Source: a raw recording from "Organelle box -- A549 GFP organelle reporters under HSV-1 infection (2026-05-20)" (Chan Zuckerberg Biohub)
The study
Live A549 human lung adenocarcinoma cells, each well carrying one of eight GFP-tagged organelle markers, are left uninfected or given mCherry-tagged herpes simplex virus 1 (HSV-1) at MOI 3, and imaged on a spinning-disk confocal every 3 h.

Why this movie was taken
It is one of 16 infected fields (well B2) with the Golgi marker GOLGA2; 9 uninfected fields (well A2) are the comparison. Fields of one well may overlap and are not independent replicates. Four panels show one field: top left, GFP-GOLGA2, a maximum projection that may not span the cells' whole depth; top right, label-free phase, one plane; bottom left, the virus's mCherry, which fills infected cells, one plane; bottom right, Hoechst (DNA), one plane. There are 8 frames, at 0, 3, 6, 9, 12, 15, 18 and 21 h after virus was added; 0.349 µm per pixel. Contrast is fixed, with gamma 0.7 on fluorescence, and the brightest parts can saturate. Bleaching, drift and focus are not corrected. Cells can move, divide or detach unseen between frames. The field was not chosen for what it shows and may be uneventful.

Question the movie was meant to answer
Do the Golgi marker, cell shape, nuclear DNA stain and viral mCherry change over 21 h after virus addition, and if so when and in which cells?

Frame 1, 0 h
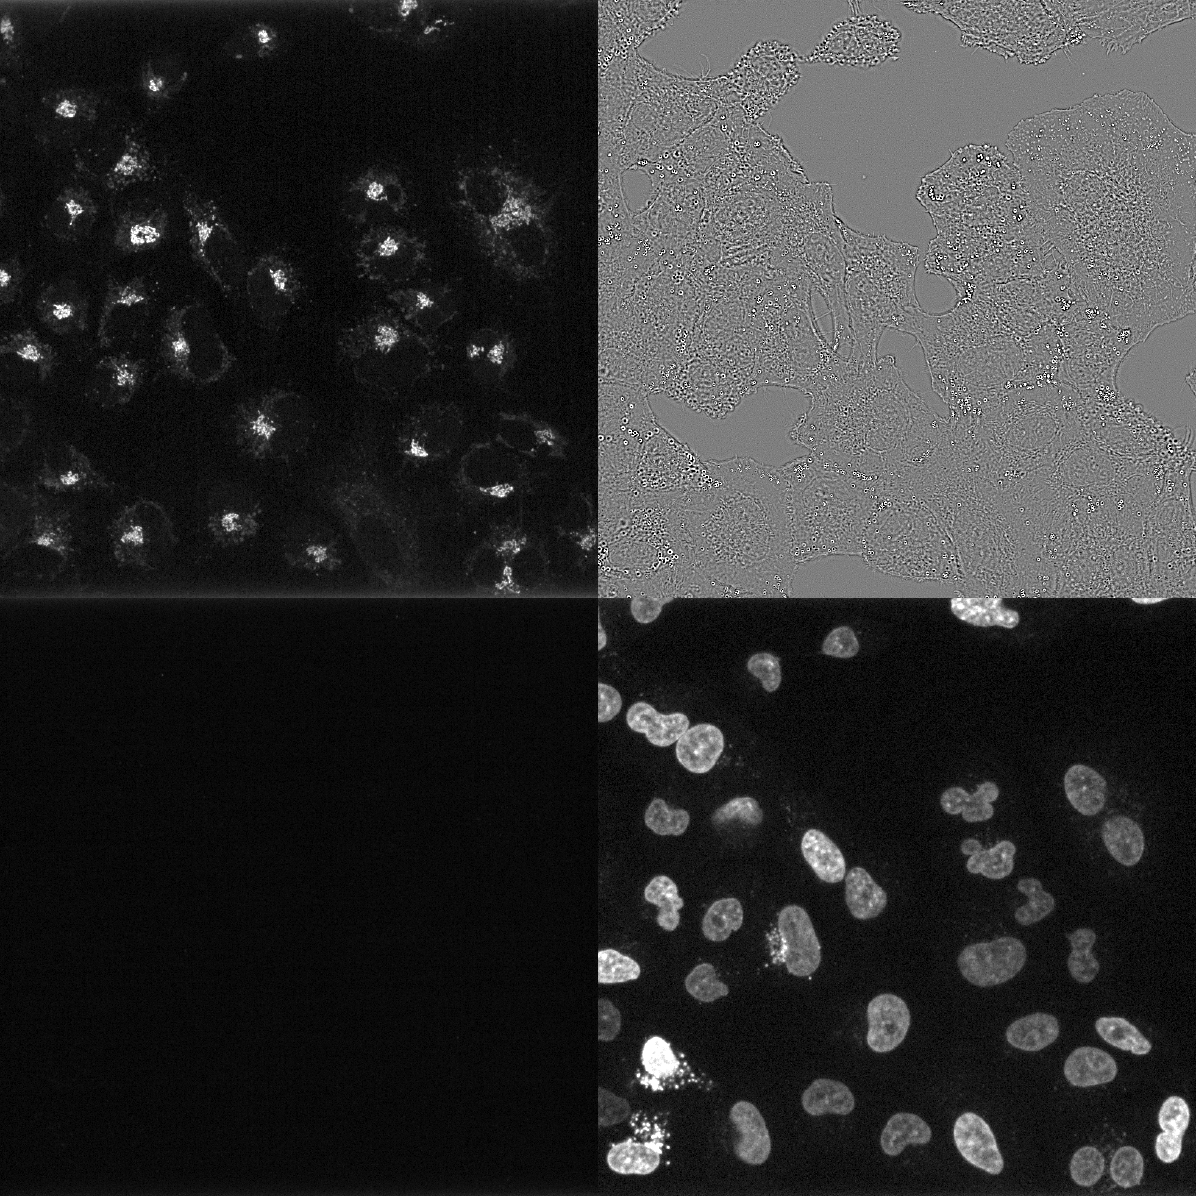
These A549 cells are lung epithelial tumour cells growing as a flat, spread sheet with cell-free gaps, and they have only just met HSV-1. GOLGA2 (GM130) is a matrix protein of the cis-Golgi; in most cells it marks a compact, knotted cluster beside the nucleus, the ribbon that microtubules and dynein normally gather near the centrosome. Some cells also carry a fainter haze and scattered puncta, so weak dispersed signal predates any viral effect.

From other work, HSV-1 capsids travel to nuclear pores, the genome is transcribed and copied in the nucleus, replication compartments push host chromatin aside, and capsids later gain their envelope at trans-Golgi and endosomal membranes. Golgi dispersal and cell rounding often follow. The experiment asks when these changes appear relative to viral mCherry, cell by cell.

No cell yet shows mCherry above background, as expected before viral gene expression; this does not reveal which cells have taken up virus. The nuclei have textured chromatin, but several are already lobed or indented, so odd nuclear shape alone cannot be read as infection. A few cells hold Hoechst-positive specks outside the nucleus, strongest around two bright nuclei; these are possibly dye in lysosomes or DNA debris, and also predate infection.

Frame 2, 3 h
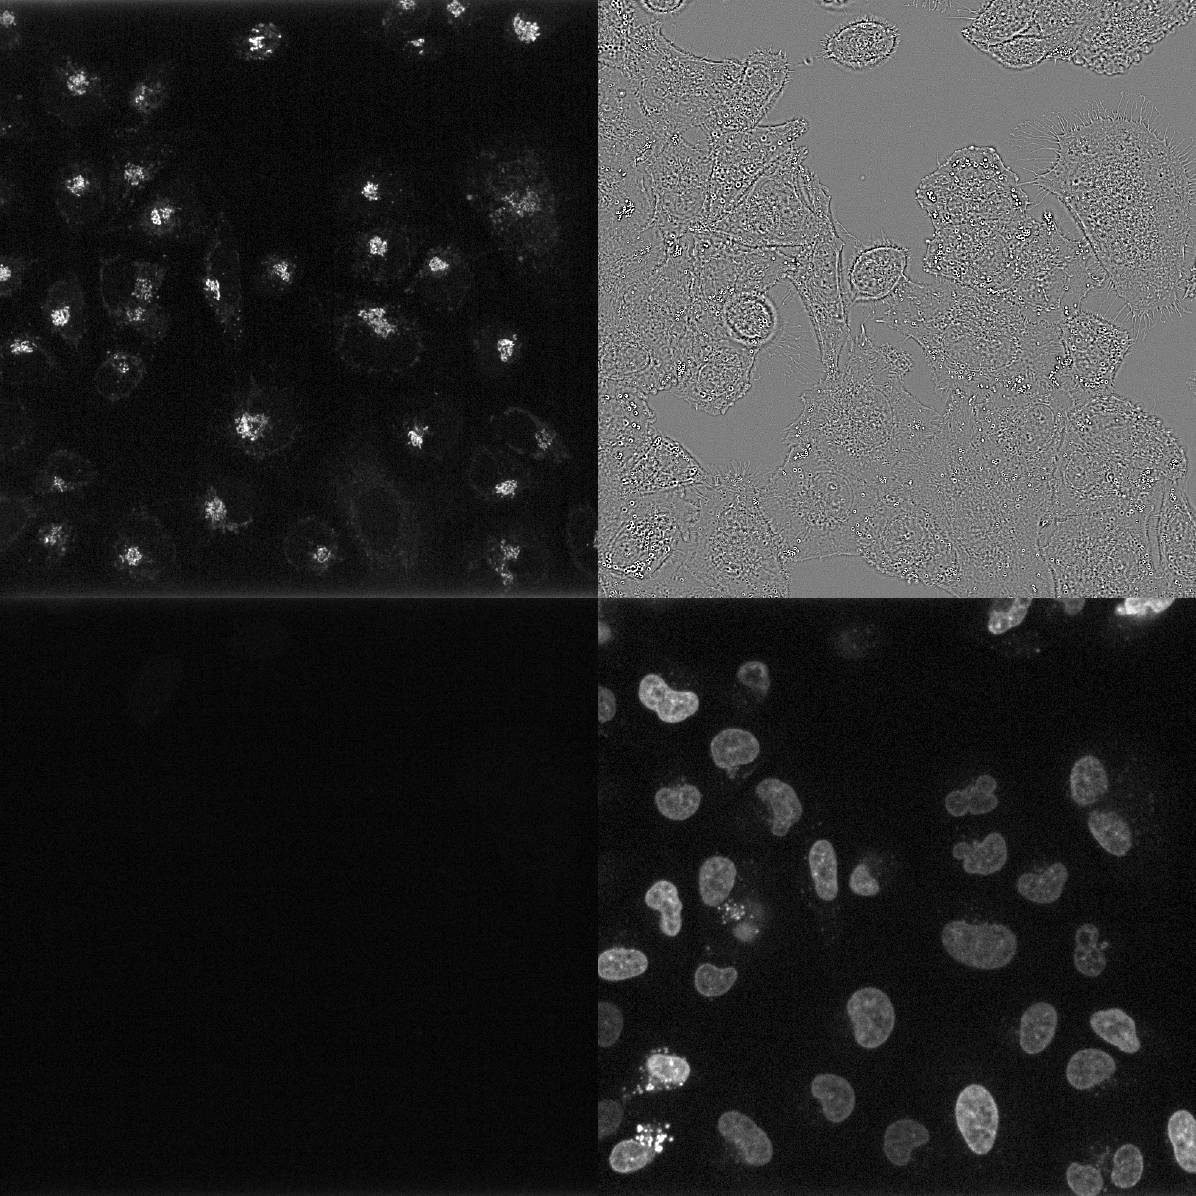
The first viral protein has become detectable: two neighbouring cells at the upper edge of the sheet now carry mCherry just above background, and the large cell with two nuclei shows a fainter, cell-shaped haze. This fits early viral gene expression, while their neighbours may be uninfected or simply below detection.

One of the two, the isolated cell, has rounded up, and its GOLGA2 has gone from a compact cluster to several separate clumps. Its nucleus is now only a blur, probably lifted out of the focal plane. In the other, GOLGA2 still lies beside the nucleus but is dimmer and looser, and its chromatin looks paler inside a brighter rim, possibly an early replication compartment.

Two cells deeper in the sheet have also rounded without mCherry, so rounding alone does not identify infection. They show no condensed chromosomes, though their nuclei are poorly focused. The large cell with two nuclei has pulled in its margin, leaving retraction fibres, and its already loose Golgi is fainter.

Most other Golgi remain juxtanuclear. Hoechst has dimmed in most nuclei, mCherry-negative ones included. Uninfected nuclei dim over the same hours too, so bleaching or focus explains part of it, but they lose only about half as much, which leaves room for an effect of virus exposure.

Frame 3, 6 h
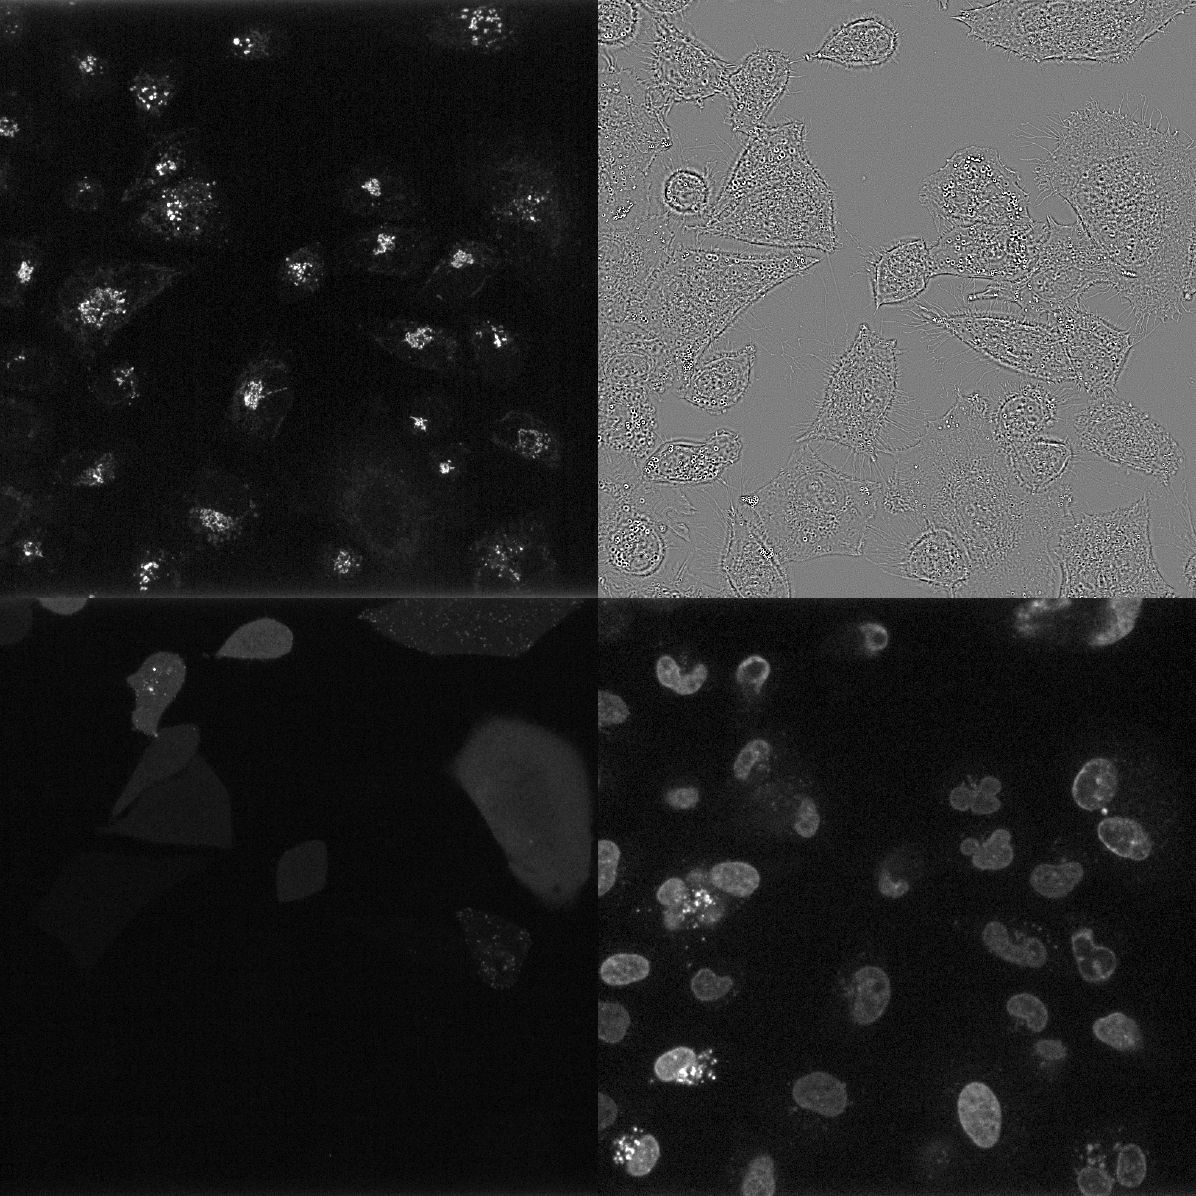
Viral expression is now established in a subset of the sheet: at least ten cells carry mCherry, at levels probably reflecting staggered infection. The two upper-edge cells that led at 3 h are the brightest, with the giant binucleate cell next. Both upper-edge nuclei now form a Hoechst-bright rim around a dark interior, as expected if replication compartments push host chromatin outward, though one optical plane cannot exclude folding, and the attached one's loosened Golgi has broken into separate clumps. Golgi elements also lie loosely spread in several dimmer positive cells.

Infected cells have probably also fused. Where neighbours with separate Golgi lay at 3 h, one of them rounded, a single outline evenly filled with dim mCherry now encloses at least three nuclei around one pooled Golgi. Membrane fusion by viral glycoproteins would do this, although wild-type HSV-1 rarely fuses cells (PMC5962101); tightly stacked cells are not excluded. The other cell that rounded without mCherry at 3 h is now positive itself, so its rounding may have preceded detectable reporter.

Many mCherry-negative cells have narrowed and retracted, widening the gaps, and most of these keep a juxtanuclear Golgi, so shape change and dispersal need not be coupled. Uninfected sheets spread and close their gaps over the same hours, which favours an effect of virus exposure over general stress.

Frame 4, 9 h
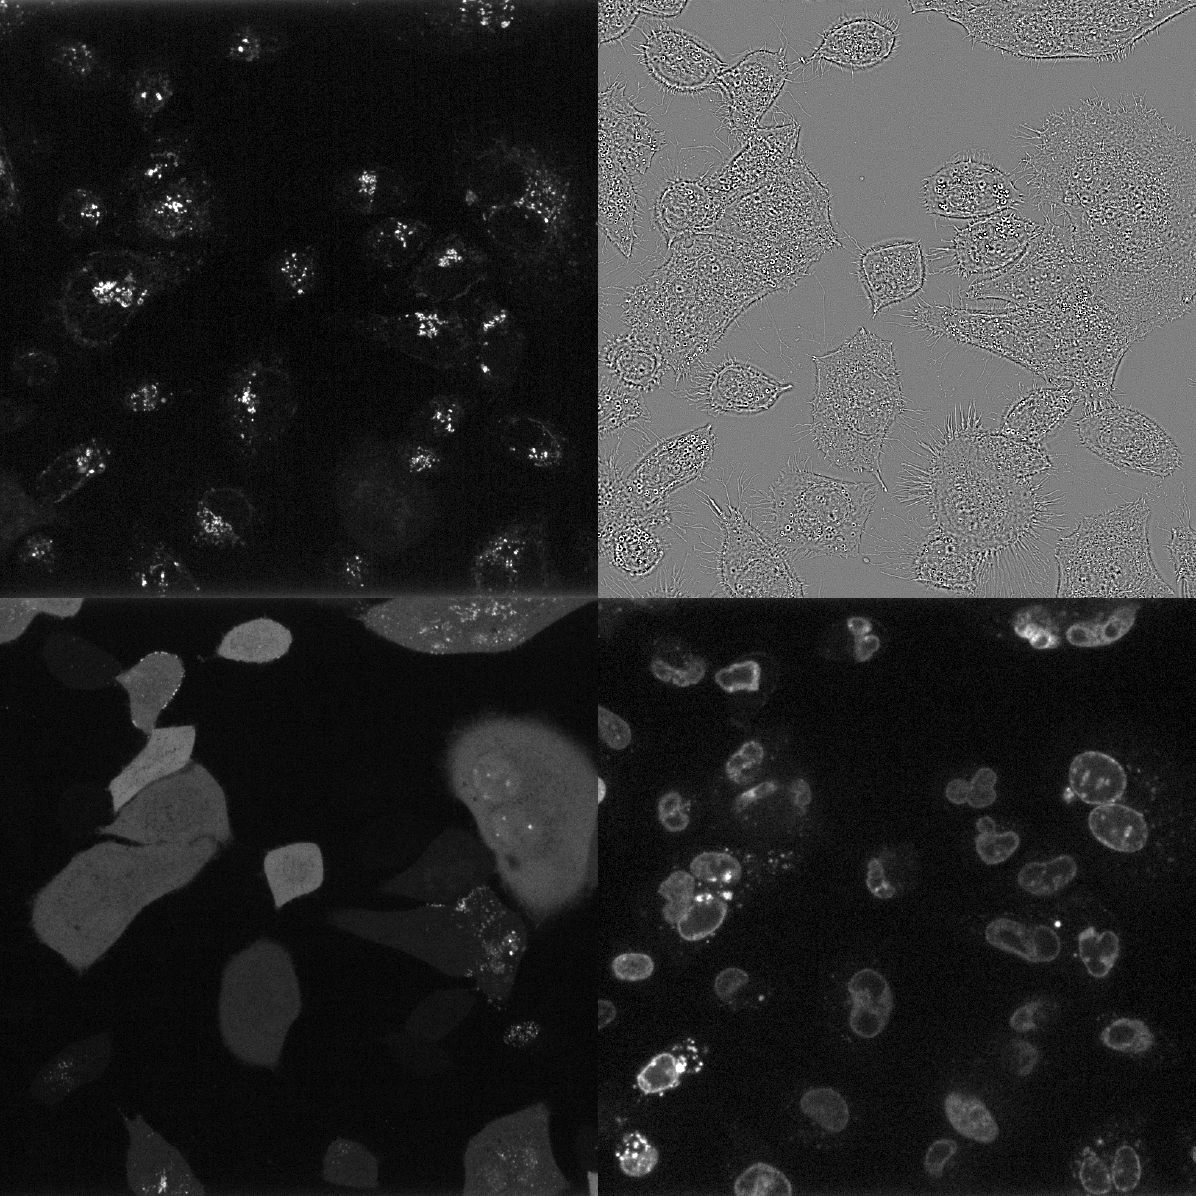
HSV-1 infection has moved from a subset to roughly two-thirds of the sheet, and most cells that were dim at 6 h now express mCherry strongly. The neighbouring large cells and the diamond-shaped cell have caught up with, or passed, the first positives, supporting staggered onset.

Nuclei are remodelling in step: many now have a Hoechst-bright rim around a darker interior, consistent with replication compartments displacing chromatin. The giant binucleate cell shows this clearly: since 3 h its two nuclear profiles have grown from about 190 to 300-350 µm², and they now touch. Its nuclei also hold mCherry foci, perhaps viral protein at replication or assembly sites. Elsewhere mCherry puncta lie over a nucleus, in the cytoplasm or along the margin; virus particles, endosomes or aggregates could explain them.

Golgi breakup is uneven. Two compact Golgi in the lower right cluster have become loose fragments while mCherry there is barely detectable, whereas the large, strongly positive multinucleate cell keeps a dense cluster between its nuclei. Reporter onset and dispersal are therefore not tightly tied.

A large mCherry-negative cell has retracted, leaving many fibres, but its nucleus remains evenly filled.

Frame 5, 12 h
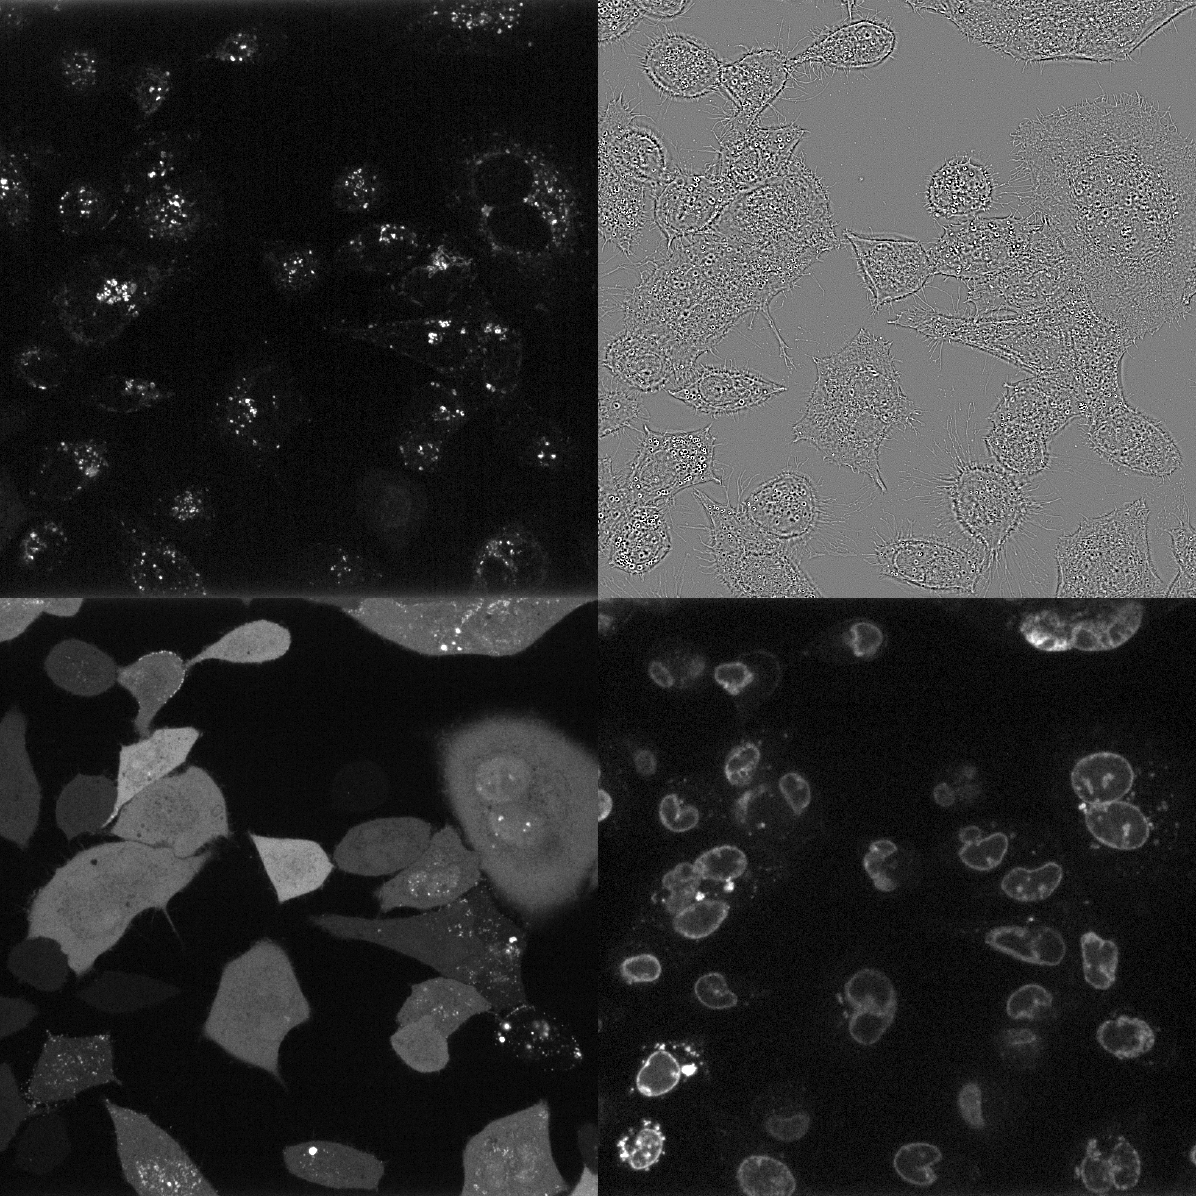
HSV-1 expression now reaches most of the sheet. Late starters have switched on: the lower right pair, barely mCherry-positive at 9 h, is now bright. A few cells remain negative or nearly so.

More nuclei have a Hoechst-bright rim around a dark interior, consistent with replication compartments spreading. One newly bright cell beside the giant binucleate cell has gained mCherry foci over its nucleus, so such foci are not unique to the giant. They could be viral protein at replication or assembly sites, though aggregates are possible.

Golgi ribbons keep breaking up, still out of step with mCherry. One cell has rounded and scattered its formerly compact GOLGA2 while mCherry is barely detectable; the large strongly positive cell still holds a dense cluster, now with fragments around it. Reporter level is therefore a poor clock for dispersal, although rounding itself can rearrange the Golgi.

Two mCherry-negative cells also changed: one rounded, and the fibre-fringed cell shrank further as its nucleus narrowed. Early infection or general stress could explain both.

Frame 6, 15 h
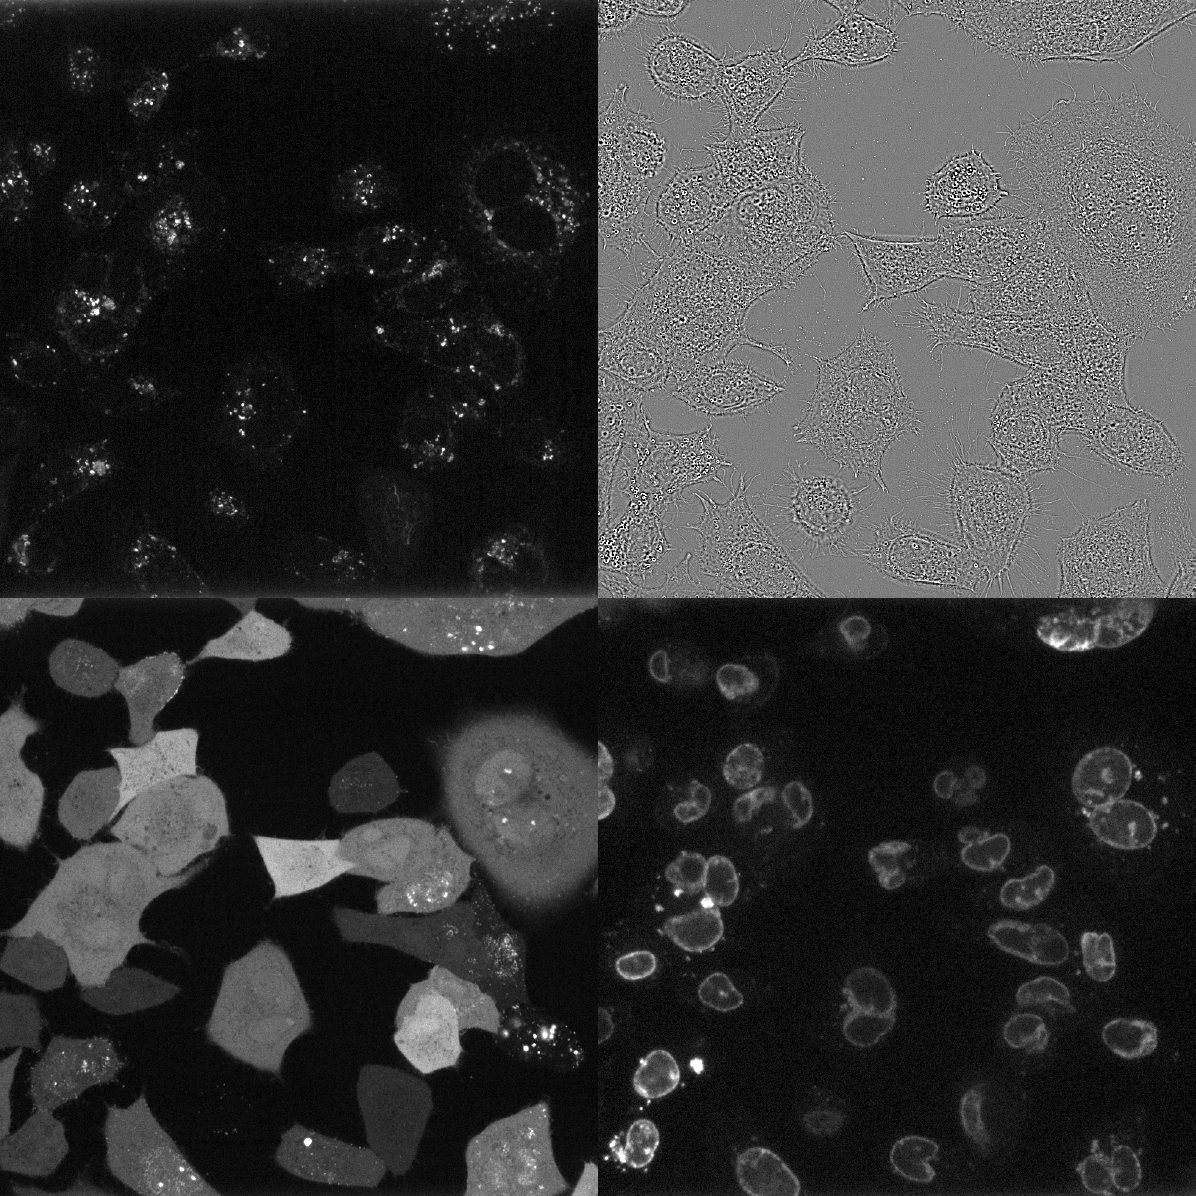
HSV-1 gene expression has now reached nearly every cell in view, and the late starters change most. The fibre-fringed cell, mCherry-negative at 12 h, is now positive and its nucleus is crescent-shaped, so its earlier retraction may have been infection preceding detectable reporter. The cell that had rounded with scattered GOLGA2 has also gained mCherry, becoming more angular while its Golgi stays fragmented. A rounded cell near the lower edge still has no diffuse mCherry, only a few faint puncta.

Two infected cells beside the giant have probably fused. At 12 h a sharp border separated a dimmer from a brighter cell; now the border is gone and mCherry is level across both, as expected if their cytoplasms have joined.

The Golgi of the large, strongly positive cell is finally giving way: its dense cluster has loosened into separate clumps with puncta spread around its nuclei. There, dispersal lagged strong expression by hours.

The mCherry foci over the nucleus of the fused pair's lower partner have intensified, and in the punctate cell below it, puncta over the nucleus since 6 h form a dense cluster. Growing replication or assembly sites could explain this; so could aggregates. Many Hoechst-rimmed nuclei persist, and infected cells remain largely attached, without obvious widespread lysis.

